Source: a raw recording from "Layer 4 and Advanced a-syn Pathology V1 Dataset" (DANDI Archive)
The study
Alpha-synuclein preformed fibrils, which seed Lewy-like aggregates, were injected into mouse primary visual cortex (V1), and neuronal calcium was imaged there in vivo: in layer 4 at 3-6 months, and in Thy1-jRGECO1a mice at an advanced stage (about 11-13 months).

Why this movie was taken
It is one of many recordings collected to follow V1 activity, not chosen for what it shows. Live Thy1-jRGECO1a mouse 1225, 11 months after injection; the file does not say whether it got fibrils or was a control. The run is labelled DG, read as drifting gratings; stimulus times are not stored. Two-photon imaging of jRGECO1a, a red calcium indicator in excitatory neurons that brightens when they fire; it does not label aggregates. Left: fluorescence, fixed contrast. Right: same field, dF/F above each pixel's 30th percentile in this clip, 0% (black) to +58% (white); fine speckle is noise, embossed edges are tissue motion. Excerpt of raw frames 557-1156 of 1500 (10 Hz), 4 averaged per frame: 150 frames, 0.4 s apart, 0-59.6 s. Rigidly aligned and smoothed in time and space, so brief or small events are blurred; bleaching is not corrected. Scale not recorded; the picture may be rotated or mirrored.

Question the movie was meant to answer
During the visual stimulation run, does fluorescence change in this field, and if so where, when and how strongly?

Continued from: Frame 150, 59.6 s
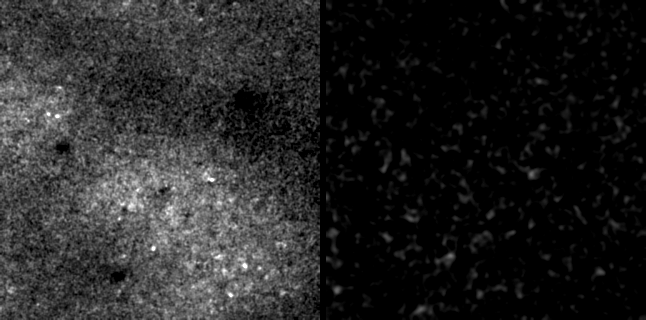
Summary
Excitatory V1 neurons admit calcium when they spike, brightening jRGECO1a. Local axons and dendrites add a diffuse neuropil signal, so the field reports both individual firing and shared drive.

The network alternated between quiet and bouts lasting one to a few seconds. Neuropil rose at about 4-5, 11-13, 14.4-16, 21, 24-26, 29, 32, 36-37.5, 40-41.6, 44-45, 48, 52 and 56-57.6 s, plus a weak rise at 8-9 s; the largest, about +20%, was at 25.2-25.6 s. Lulls fell about 4-12% below baseline, as at 6.4, 18.4, 30.4, 38.8 (deepest), 42.8, 54.4 and 59.2 s, probably as synaptic drive stopped and calcium was cleared. Baseline did not drift, so bleaching is negligible.

In each bout a sparse subset of neurons flared, often to the top of the dF/F scale, and many cleared within about a second. Participants changed within and between bouts, but groups returned. Opposite changes in neighbours at 25.6 s and ring-shaped somata support genuine cellular firing. Small axial shifts or blood-volume changes could still contribute to the diffuse signal; a vessel profile changes near 58.4 s.

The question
Fluorescence clearly changes. Scattered neurons rise transiently to near or above +58%, where the display saturates, most visibly in the central and lower neuropil; dF/F is damped in the dim upper tissue, so activity there is under-shown. Neuropil changes are broader and weaker, from about -12% to +20%. Compare 18.4 s (lull), 25.6 s (largest bout), 36.4 and 56.4 s (different active groups) and 38.8 s (near silence).

The shared signal repeats every 4.0 s, a component carrying about 30% of its variance. A significant 4.0 s component also appears in four other runs labelled DG, one from this mouse (weaker, 13%) and three from other mice (25-52%), but not in the spontaneous clip from this mouse (1%), where the shared signal fluctuates about a third as much. Pacing by the visual stimulus is therefore likely, though without stimulus times no event can be assigned to a particular grating. With treatment unknown and no control shown, nothing can be concluded about alpha-synuclein.

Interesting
1. The 4 s rhythm most likely follows the stimulus cycle rather than an intrinsic rhythm. Individual bouts still vary in timing and size, and other frequencies are present, so arousal or spontaneous drive probably adds to it. Light leaking from a screen would not give the regional differences and single-cell changes. Recurrence: sure; stimulus origin: fairly sure. Align with stimulus, pupil and running records.

2. Groups of neurons return. One (upper neurons, a lower pair, a cell left of the lower vessel) is co-active near 16, 36.4 and 48.4 s, well above chance, and overlaps the 25.6-26.4 s group. The neuron below and left of the central vessel belongs elsewhere: it is strongest near 24, 40.4, 44, 46.8-48 and 56.4 s, moderate near 4.4, 20, 37 and 51 s, and absent near 12, 29 and 32 s. A neuron just right of that vessel fires late in bouts (5.6, 25.6, 37.2, 49.6, 57.6 s), always at nearly the same point of the 4 s cycle. Selective participation: fairly sure. Orientation tuning or stimulus timing is a guess; slight tissue shifts accompany some group events, so running or focus change is another. Test against stimulus order and running.

3. Some neurons precede the neuropil rise (3, 24, 35.6 s) or outlast its fall (26.4, 49.6, 58.4 s). Slow indicator decay is an unlikely cause, since half-decay is 0.11-0.18 s in V1 of anaesthetised Thy1-jRGECO1a mice [PMC6181368], but smoothing and motion could mimic it. They may follow separate inputs or sustain recurrent firing. Confidence: moderate. Test with faster imaging, neuropil-corrected traces and targeted electrophysiology.

